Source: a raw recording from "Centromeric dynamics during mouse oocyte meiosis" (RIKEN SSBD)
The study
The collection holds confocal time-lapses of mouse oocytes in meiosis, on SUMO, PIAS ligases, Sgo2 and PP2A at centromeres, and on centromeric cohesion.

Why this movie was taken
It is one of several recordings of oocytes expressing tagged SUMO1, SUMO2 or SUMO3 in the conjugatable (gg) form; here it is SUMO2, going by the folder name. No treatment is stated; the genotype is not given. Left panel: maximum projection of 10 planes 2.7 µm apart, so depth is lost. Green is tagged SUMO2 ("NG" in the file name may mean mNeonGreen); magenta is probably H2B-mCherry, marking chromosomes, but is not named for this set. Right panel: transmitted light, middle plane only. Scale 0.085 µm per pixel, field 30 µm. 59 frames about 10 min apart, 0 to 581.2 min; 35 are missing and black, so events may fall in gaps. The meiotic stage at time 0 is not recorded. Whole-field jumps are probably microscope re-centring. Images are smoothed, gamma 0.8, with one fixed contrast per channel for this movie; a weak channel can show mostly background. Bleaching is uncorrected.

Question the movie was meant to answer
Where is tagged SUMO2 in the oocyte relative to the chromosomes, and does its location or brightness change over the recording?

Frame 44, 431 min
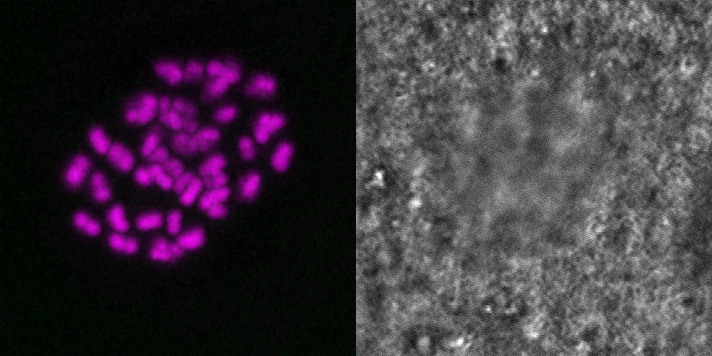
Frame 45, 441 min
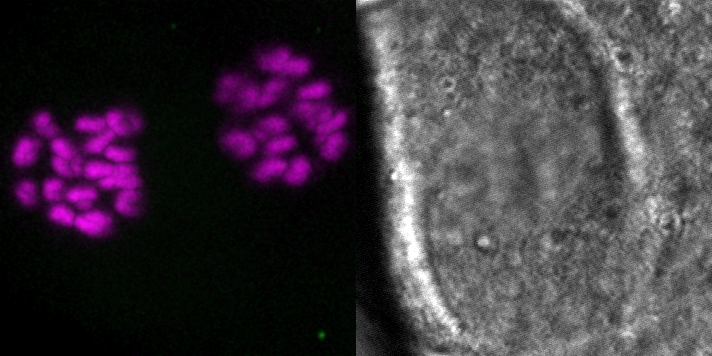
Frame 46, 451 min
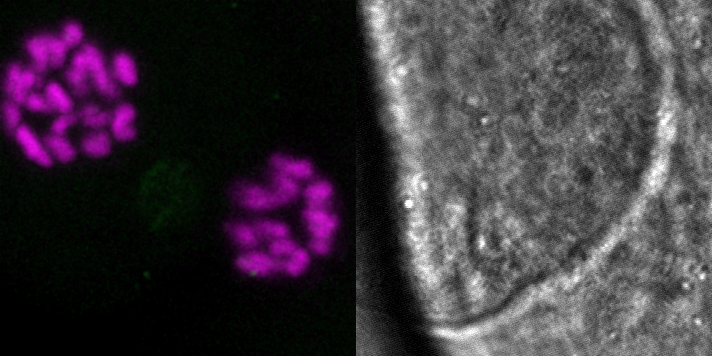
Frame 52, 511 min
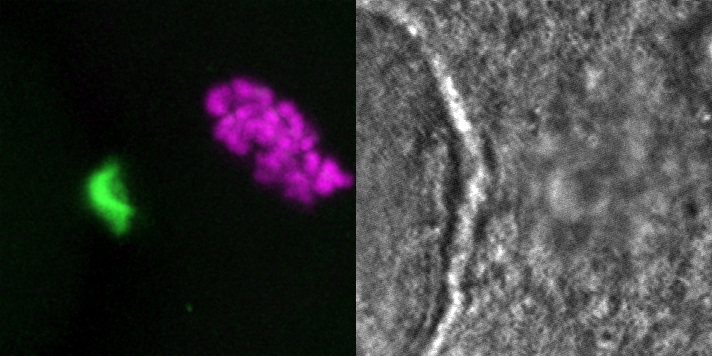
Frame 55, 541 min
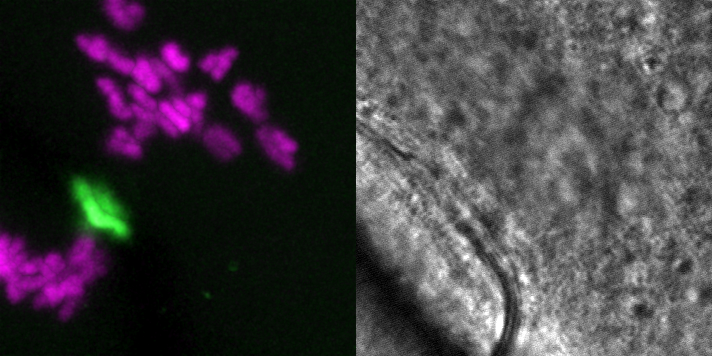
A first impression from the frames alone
Tagged SUMO2 fills the division site late and steeply, becoming the brightest SUMO2 structure of the recording. Seen: a faint haze 5-6 µm wide between the sets at 451 min becomes a sharp crescent on the cell boundary by 481 min and is much brighter at 511 min, far above any chromosomal signal. No distinct midzone structure is seen at 441 min, when the sets are already 18 µm apart. Inference: SUMO2 or its conjugates are recruited as the central spindle is compacted by the furrow, not when the midzone first forms. My notes cite antibody staining of mouse anaphase I that found SUMO2/3 only on chromosomes, so this pool may be late, missed by antibody, or produced by overexpression. The tag alone cannot separate conjugated from free SUMO2.

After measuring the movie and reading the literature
SUMO gathers late where the oocyte divides
In a dividing mouse egg cell, a fluorescent version of the protein tag SUMO2 shows only a faint haze between the separating chromosomes, then over about an hour builds up into a very bright patch where the small polar body pinches off; a bright patch was at this site in all six recordings examined.

The decisive tests could not be run: there is no free-tag or non-conjugatable SUMO movie, no raw z-stack and no endogenous staining here. What follows is therefore about tagged SUMO in maximum projections.

When a mouse oocyte finishes meiosis I, the spindle between the two chromosome sets is squeezed into a midbody as the polar body pinches off. The reader reported that tagged SUMO2 appears there late and steeply. The pixels bear this out. At 431 and 441 min, with the sets 8.5 and 17.6 µm apart, the gap holds only a broad haze about 1.5 times its flanks. At 451 min a streaky 6 x 5 µm disc appears, no brighter than the brightest chromosomal spots. By 481 min it is a crescent with 5.7 times the summed signal, and it more than doubles again by 511 min despite clipping. Cytoplasm and chromosomes change far less. Projection could turn signal spread over many planes into a brighter compact one, so some compaction is not excluded.

A bright structure is at the division site in 6 of 6 oocytes. Its absence at 17-24 µm separation holds in 3 of 3 that could be measured, all SUMO2. In 3 of 4 SUMO2 oocytes the chromosomes fade to near cytoplasmic level while it is still bright. Against general persistence, it is not seen late in L12 and weakens in L17. L11 is ambiguous at frames 50-52. 'Brightest of the recording' needs a caveat, since the intact nucleus saturates in movies that start earlier.

The interpretation is only partly supported. Late net accumulation is well supported for tagged SUMO2. That furrow compaction causes it is untested; loading set by cell-cycle exit fits as well. Midbody identity rests on position. The cited antibody result is genuine but lists anaphase I and then metaphase II, so it does not conflict with a telophase pool.

SUMO at the midbody is known in mitotic human cells: SUMO2 and PIAS3 have midbody fractions, and SUMOylated KIF4A promotes abscission. In worm oocytes SUMO peaks in the central spindle in early anaphase and then leaves. What is left as new is the timing in mouse meiosis I. The likely source paper (Ding et al. 2018, cited) could not be read, and this movie is linked to its Figure 1E. I rate this a repeatable observation and a new case of a known kind.

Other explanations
1. Compaction of SUMO already on the spindle, no new recruitment (about 15% as main cause). For: a 1.5x haze at 431-441 min, 1.3-1.9x in L17 frame 46, and a disc at 451 min. Against: the projected sum rises 5.7x from 451 to 481 min at similar area, then again. A maximum projection can hide signal spread over many planes, so only raw stacks would close this.

2. Overexpression or tag effect: surplus NG-SUMO bound or trapped in the dense midbody (about 25% as a substantial contributor). For: SUMO1, 2 and 3 all do it; published antibody staining of anaphase I found SUMO-2/3 only on chromosomes. Against: an inert free tag should not exceed cytoplasm 15-fold (inference); that staining series names anaphase I, then metaphase II, without telophase. No control movie available.

3. The structure existed earlier but outside the imaged planes (about 10%). For: the field jumped at 441 min; L11 frames 50-52 are ambiguous. Against: both sets are imaged at 441 min in a stack of about 27 µm, and absence repeats in 3 of 3.

4. Autofluorescence, bleed-through or scaling artefact (under 5%). Contrast is fixed within a movie and green far exceeds red. All movies carry NG, so midbody autofluorescence is not formally excluded.

5. Recruitment set by cell-cycle exit rather than furrow compaction. Equally compatible; nothing here separates the two.

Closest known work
NEAREST: PMC9913629 (opened): states, citing earlier work, that SUMO2 and PIAS3 have midbody-localised fractions in cytokinesis. Aurora B-SUMO2/3 products decline from anaphase and the midbody is virtually devoid of them. Same: SUMO2 at the midbody. Differs: human mitotic cells; argues against SUMO-Aurora B as the substrate. Left as new relative to the papers opened: the live time course in mouse oocyte meiosis I, late against chromosome separation.

PMC7390632 (opened): introduction states that SUMO accumulates at the midbody during cytokinesis (citing Fu 2005, Nie and Boddy 2016, Pelisch 2017); SUMOylation of KIF4A promotes abscission. Differs: human cells, one substrate, no live SUMO time course in the passages read.

PMC11496499 (opened): mouse oocytes; SUMO-2/3 antibody only on chromosomes at anaphase I, Aurora B in the midzone without it. Agrees with no midzone structure at 441 min; telophase is not among the stages listed.

PMC6679583 (opened): C. elegans oocytes; GFP::SUMO in the central spindle peaks in early anaphase and leaves in late anaphase. Differs: opposite timing.

PMC4616058 (opened): SENP3 lies between the separating chromosomes at anaphase-telophase I in mouse oocytes. Related enzyme, not SUMO itself.

PMC9194678 (opened): SUMO2/3 in mouse oocyte nuclei and at metaphase II; no midbody claim in the passages read.

Wang et al. 2010, Cell Cycle (cited): a guessed PMC id was not in the open collection, so not read.

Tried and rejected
- A chromosome mask at red above 60 picked up crescent pixels (chromosomal 99th percentile near 250). Redone with the crescent excluded.
- The same mask also cut bright crescent pixels, so late sums in a check are low; a check sums are used for 511 min onwards.
- A uniform threshold failed in L17, where it marked cytoplasm; replaced by a colour-ratio mask.
- That ratio mask catches only a fragment of the faint 451-min disc, so a check is used for it.
- Structures in L11, L17 and L20 touch the image edge or nearly do, so their sums are not used as growth.
- General persistence of the crescent was dropped: L12 and L17 speak against it.
- The last two literature searches were refused because the search limit was reached.

